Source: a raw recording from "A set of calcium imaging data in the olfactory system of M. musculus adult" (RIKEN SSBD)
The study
In vivo two-photon GCaMP imaging of the adult mouse olfactory system (sensory neuron cell bodies, their axon terminals in glomeruli, mitral/tufted cells), comparing activity during nasal airflow and during odors.

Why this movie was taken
It is one trial of a series on mechanosensory (airflow) responses, not selected for its content. It shows olfactory sensory neuron cell bodies in the epithelium; GCaMP (variant not recorded) brightens when calcium rises. The site and an unnamed odor are inferred from the folder name "OE_odor". Artificial sniffing, about one cycle per 0.6 s (inferred). Stimulus times are not recorded; odor onset near 49 s is only inferred from other trials' signal timing. Both panels show the same 509 x 24 µm strip (0.66 µm per pixel, enlarged 3x). Top: fluorescence, gray. Bottom: dF/F against the 42-47 s mean: black no change, red to yellow to white increases, blue to cyan decreases. 282 frames, 0.106 s apart, each the mean of 3 scans, covering 30.0-59.8 s of a 60 s recording. Blurring limits fine detail; there is no motion or bleaching correction, and airflow may move the tissue.

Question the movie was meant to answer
Does fluorescence in these cell bodies change during artificial sniffing or around the presumed odor period, and if so where and when?

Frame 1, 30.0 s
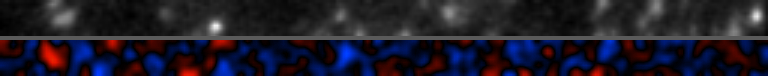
Olfactory sensory neurons are bipolar cells. Each sends a dendrite to the mucus, where its cilia carry typically one type of odorant receptor, and an axon to the olfactory bulb. In the known pathway, receptor activation raises cAMP through Golf and adenylyl cyclase III. This opens CNG channels, and a calcium-activated chloride current adds to the depolarization. Spiking then opens voltage-gated calcium channels, so GCaMP in the cell body mostly reports firing. In other work, some odorant receptors also sense mechanical stimuli and use the same Golf and cyclase cascade (PMC7198493). The trial can therefore ask whether artificial sniffing alone drives these cells, and whether the presumed odor later recruits the same ones or others.

At this moment the epithelium shows no coordinated response. A few cell bodies, roughly 6–9 µm across, stand out from dim neighbours, which could reflect higher resting calcium, more GCaMP or better focus. Increases and decreases are mixed along the strip as small, weak patches, as expected from noise. The clearest increase covers only part of a bright cell or small cluster near one end, and the opposite flank is dimmer. Several other bright cells are paired in the same way, as they would be if the tissue lay about 0.5–1 µm from its 42–47 s position. Displacement therefore explains this patch better than spontaneous firing. A single frame cannot reveal sniff-locked activity.

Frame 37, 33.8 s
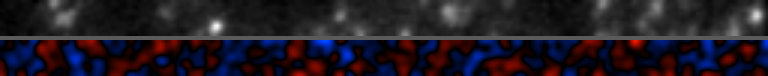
The olfactory neurons stay near their resting calcium level, with no sustained or shared rise. The bright cell bodies keep nearly the same fluorescence over almost 4 s, while weak increases and decreases between them keep rearranging, as noise would. The tissue itself does move in time with the presumed sniffing: the strip shifts back and forth by about 0.1 µm either way every 0.6 s. Airflow was therefore probably pulsing through the nose, yet it drove no visible build-up of calcium. Small sniff-by-sniff changes remain possible, because slow GCaMP decay would blur a 0.6 s cycle.

The strong increase at the bright cluster near one end has weakened, but a faint increase on one flank and a decrease on the other persist. Several other bright cells, including one near mid-strip, also keep a decrease on that same flank. The tissue lies on average about 0.4 µm from its 42–47 s position throughout this interval, and a slow drift of that size accounts for the paired pattern. A modest calcium difference cannot be excluded.

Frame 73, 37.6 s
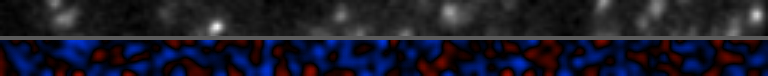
The olfactory neurons remain at rest: no cell body shows a sustained calcium rise from 33.8 to 37.6 s. The same cells stay bright at similar levels, so their brightness probably reflects stable GCaMP content, resting calcium or focal position rather than bursts of firing. Fluorescence tilts upward along most of the strip at 35.9 s, dim tissue included, but the change is back to baseline about 0.1 s later. A calcium signal read through GCaMP would rarely vanish so fast, and the tissue is shifted sideways at that moment, so a brief movement explains it better than a shared response. The slight tilt toward decreases at 37.6 s also extends into dim tissue between cells, arguing against a response in particular neurons.

Fluorescence is not consistently above its later 42–47 s average, so strong bleaching or a slow shared calcium decline is unlikely. The paired flank changes at the end cluster have become less distinct as the tissue drifts toward its later position. The 0.6 s tissue movement continues, so sniffing is probably under way, and any airflow response here is too small, too brief or too sparse to show.

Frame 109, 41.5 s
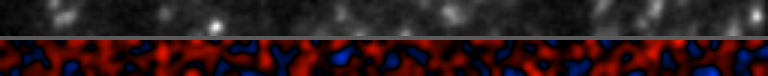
The olfactory neurons still show no lasting calcium response. Fluorescence tilts upward along nearly the whole strip at 39.5 s and again at 41.3–41.5 s, but in between, at 40.2 and 40.8 s, increases and decreases are mixed again. Both rises are weak, last 0.1–0.2 s and include dim tissue between cell bodies. Because each neuron typically carries one receptor type, an odor-like drive should pick out particular cells. Airflow could in principle act more broadly, but the bright cell bodies do not lead these rises.

Tissue movement explains them better. The strip brightens when it shifts toward one end, and it moves with two rhythms, one every 0.6 s that matches the presumed sniffs and a weaker one about every 0.9 s, possibly the mouse's own breathing. The strongest shared rises, counting the one at 35.9 s, come at intervals of about 1.8 s, as expected when the two rhythms coincide. One bright cell near mid-strip dims by almost a fifth at its centre at 39.5 and 41.5 s while its surroundings brighten, which a change in illumination alone would not do. Nothing yet identifies an airflow-responsive neuron, although a very small shared calcium signal could hide under this movement.

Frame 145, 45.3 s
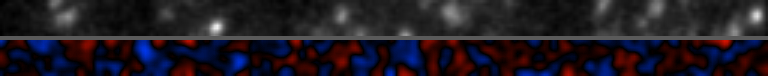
The olfactory neurons remain at rest, and the weak brightening shared along the strip at 41.5 s is gone by 42.1 s. The mid-strip cell that had dimmed and changed outline regains its compact shape and brightness at that same moment. This joint reversal favours brief tissue displacement over a calcium rise in that cell or its neighbours. A fast, small shared calcium signal is not ruled out, because the GCaMP variant and its decay time are unknown.

From 42.1 to 45.3 s the bright cell bodies hold nearly steady, and small increases and decreases rearrange from one view to the next. A slight upward tilt at 44.0 s is gone by 44.6 s. The strongest decrease now lies in dim tissue beside a faint cell, so it does not mark a silenced neuron. These views fall inside the 42–47 s reference period, so they should average close to zero; this shows stability, not absence of tonic airflow-driven activity.

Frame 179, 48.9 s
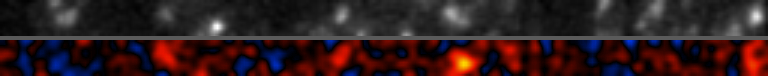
Some olfactory neurons are starting a calcium response, the first change here that picks out particular cells. They stay at rest until about 48.4 s. A weak rise at 48.2 s spreads along most of the strip, dim tissue included, but it is gone 0.2 s later, like the earlier shared rises, so it is probably movement and not the start of the response. One side of a pair or small cluster just past mid-strip then leads, up about 30% at 48.7 s while dim tissue is at baseline, and about 60% at 48.9 s. By then the faint cell, the mid-strip cell, the cell at one end and a dim cell beyond the pair have gained roughly 20–30%. The brightest compact cell and the bright body of the cluster at the opposite end change little.

This selectivity is what odor reaching neurons with different receptors would produce, and the timing fits the presumed onset near 49 s. If so, cAMP-driven firing is probably loading these cell bodies with calcium. Airflow-driven firing is less likely, because sniff-rhythm movement has been present since 30 s without any clear cell-by-cell calcium rhythm. Sideways displacement explains the rise poorly, since the strongest increase has no matching decrease, and a depth shift should have changed the compact cell too. Persistence would settle this.

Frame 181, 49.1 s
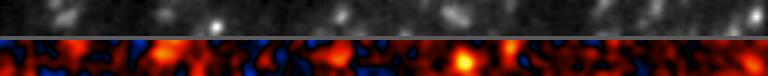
A subset of olfactory neurons is now loading with calcium: over 0.2 s the rise strengthens at the same cell bodies. In the pair just past mid-strip, the initially dimmer side gains nearly 90% and almost matches its neighbour, which hardly changes, so the off-centre increase is probably one cell firing beside a less responsive one. The faint cell passes 50%, the mid-strip cell reaches about 35%, and the end cell stays raised by about 20%. The dim cell beyond the pair climbs fastest, from about 25% to 65%. Dim tissue brightens slightly too, but only by a few percent, much as in the earlier movement-linked rises. The brightest compact cell stays sharp and nearly unchanged, which makes a shared depth shift less likely than at 48.9 s.

Several neurons rising together beside silent ones fits an odor activating several receptor types, with spikes opening voltage-gated calcium channels, though airflow-sensitive neurons could look similar. Two weaker recruits probably join them. One flank of the cluster at the opposite end rises by about 40%, several times more than the earlier flank changes there and with the tissue close to its reference position. A dim cell at the edge of the strip, beside the compact cell, gains about 30%.

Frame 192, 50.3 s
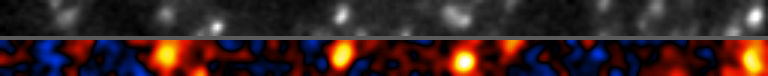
Four olfactory neurons now hold a large, sustained calcium load, the persistence that was needed to separate a response from tissue movement. The responsive cell in the pair just past mid-strip gains about 120% by 49.3 s and creeps on to about 140–150% by 50.0 s. The mid-strip cell climbs in a step between 49.3 and 49.5 s and then slowly to about 90%, the end cell reaches about 60%, and the faint cell rises unevenly past 100%. None of them falls back across about two presumed sniff cycles. Continued firing, slow GCaMP decay or both could bridge the cycles.

The staggered rises probably reflect differences in receptor sensitivity or odor delivery through mucus. The dim cell beyond the pair is a fifth responder and one of the quickest: it gains about 75% by 49.2 s and then levels off. The flank of the opposite-end cluster and the dim cell beside the compact cell fluctuate but stay raised by about 25–50%, so they too probably belong to responding neurons. The brightest compact cell still shows no clear gain and most dim tissue changes little, so the response is sparse, as expected when each neuron carries one receptor type. An odor therefore remains likelier than airflow alone.

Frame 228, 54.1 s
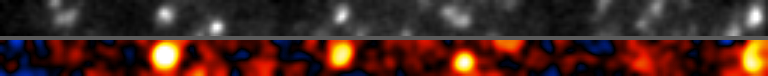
The responding olfactory neurons now follow different time courses, so calcium load is being set cell by cell. The faint cell climbs past 150% by 50.9 s, keeps rising to more than 200% at about 52 s, and stays near there to 54.1 s. The pair, mid-strip and end cells peak at about 51.6–52 s, near 165%, 125% and 85%, then ease by roughly an eighth to a quarter. Raw fluorescence shows these plateaus too, so clipping of dF/F does not create them. No clear sniff-by-sniff ripple rides on them once tissue movement is allowed for, which fits continued firing smoothed by slow calcium clearance and GCaMP decay. The partial declines could reflect calcium–calmodulin feedback on the CNG channels, known in these neurons (PMC7198493), or odor leaving the mucus. The faint cell's low baseline inflates its percentage.

The dim cell beyond the pair holds about 80% until 52.4 s, then falls to about 50%. The flank of the opposite-end cluster and the dim cell beside the compact cell both peak near 60% at about 51.7 s and then decline, so they look like weaker responders. A dim spot between the pair and the end cell instead creeps up to about 25%. The compact bright cell gains only about 10%, slowly. The brief brightening of dim tissue at 54.1 s resembles the earlier movement-linked rises.

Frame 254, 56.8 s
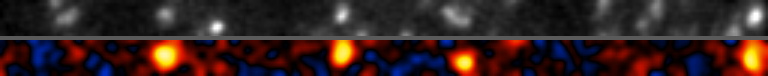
All the main responders are now losing calcium load, each at its own pace. From 54.1 to 56.8 s the faint cell falls from about 200% above rest to about 135%, although clipped dF/F hides much of this until about 56.4 s. The responsive cell of the pair drops just as much in proportion, from about 130% to 90%. The mid-strip and end cells ease by about a fifth, to roughly 80% and 60%. Calcium extrusion now probably outpaces entry, as firing falls through adaptation or odor clearance. Slow GCaMP unbinding would stretch any of these declines, and without stimulus times the offset cannot be placed.

The weaker responders fall faster in proportion: the dim cell beyond the pair, the flank of the opposite-end cluster and the dim cell beside the compact cell have each lost nearly half or more of what they held at 54.1 s. The shared brightening of dim tissue is largely gone by 54.5 s, whereas the cellular responses persist, again separating the two. The dim spot between the pair and end cell keeps a weak rise of about 20–25% without declining much, as a slow, weak responder would, though light from neighbouring cells could contribute. The compact bright cell stays about 10% above its baseline.

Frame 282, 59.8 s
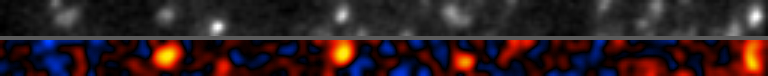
The responding neurons keep shedding calcium at different rates, and the four strong ones are still well above rest when the movie ends, about 11 s after the rises began. In the last second the pair cell holds about a third of its peak gain, the faint cell somewhat over two fifths, and the mid-strip and end cells about half. The faint cell continues down at about 15% of baseline per second, nearly as fast as before; brief brightenings, such as one at 59.3 s, interrupt the decline and are probably movement. The end cell's increase stays strongest on its inner flank, as it has been since the rise, so a responding cell may overlap the bright one there; clipping in the bright centre also hides some of the gain.

Weakening but continued firing, from adaptation or lingering odor, would probably explain these tails. Slow calcium clearance and GCaMP decay could also contribute. The weaker responders have nearly returned to rest. The weak spot between the pair and end cell still holds about 20%, so it is probably a real but slow response. The compact bright cell ends about 10% up, small enough to be blur from neighbours or a focus change. Overall, sustained changes appear in a few neurons around the presumed odor period. Before it, tissue movement follows the sniff rhythm, but no neuron shows a clear airflow response; small sniff-locked signals remain possible.

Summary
Each olfactory sensory neuron typically expresses one receptor type. In the known pathway, receptor activation raises cAMP, opens CNG channels and causes firing, and calcium entering with the spikes brightens GCaMP in the cell body. From 30 to about 48.4 s, the neurons showed no sustained calcium response. The tissue moved by about 0.1 µm either way every 0.6 s, in time with the presumed sniffing, and brief shared brightenings that included dim tissue went with this movement. At 48.5–48.9 s, calcium began rising in selected neurons. A cell in the pair just past mid-strip led, followed within 0.1–0.2 s by the faint, mid-strip and end cells and a dim cell beyond the pair. Two weaker sites, a flank of the opposite-end cluster and a dim cell beside the brightest compact cell, joined by 49.1 s. The pair, mid-strip and end cells peaked at about 52 s, gaining about 165%, 125% and 85%; the faint cell exceeded 200% and stayed near there to 54 s. All then declined. At 59–60 s the pair cell kept about a third of its peak, the faint cell somewhat over two fifths, and the mid-strip and end cells about half, probably through weakened firing, slow calcium clearance and GCaMP decay.

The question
The movie answers this partly. Fluorescence clearly rises in four strong and about three weaker sites near the presumed odor onset: from 48.5–49.1 s, peaking for most at 51–52 s, and still raised in the strong cells at 59.8 s. Their persistence beside unresponsive neurons argues against movement alone. In two other trials of the same strip, the strong cells rise within about 0.2 s of the same times and reach similar levels, which points to a repeated stimulus and not spontaneous firing. An odor response is likely but not proven, because stimulus times are unrecorded and none of these trials is an odor-free control. For airflow, tissue movement at the sniff rhythm shows that sniffing was probably under way from the start, yet no neuron shows a sustained or cell-specific response before 48.4 s. In the cells tested, a cell-specific sniff-locked change of about 6% would have been noticed; smaller changes, ones shared by all cells, and tonic activity cannot be excluded, since the reference period itself probably includes sniffing.

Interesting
1. The responders rise and decline on different schedules. The pair cell is first to rise and, of the four strong cells, falls furthest relative to its peak; the faint cell peaks last; the dim cell beyond the pair rises fast and is nearly back to rest by the end. Receptor sensitivity, adaptation or odor access through mucus could differ. I am fairly sure of the differences, which recur in the other two trials, but unsure of the cause. Repeated trials at several odor concentrations, with recorded stimulus times, would test this.

2. The brightest compact neuron hardly responds beside the faint responder: it gains about 10%, slowly, which blur or focus could explain. It probably carries another receptor, but saturated GCaMP or poor health is possible. The lack of a strong response is clear, its reason is not. An odor panel, then forskolin to raise cAMP directly, would separate these; the faint cell's low baseline also inflates its dF/F.

3. Weak brightening shared with dim tissue recurs at 35.9, 39.5, 41.3–41.5, 48.2 and 54.1 s. It lasts 0.1–0.3 s and goes with tissue shifts that combine the 0.6 s rhythm with a slower one of about 0.9 s, possibly the mouse's own breathing. I am fairly confident that movement causes most of it. A calcium-insensitive red marker and recorded nasal pressure, with airflow on and off, would decide whether a small shared calcium signal lies underneath.

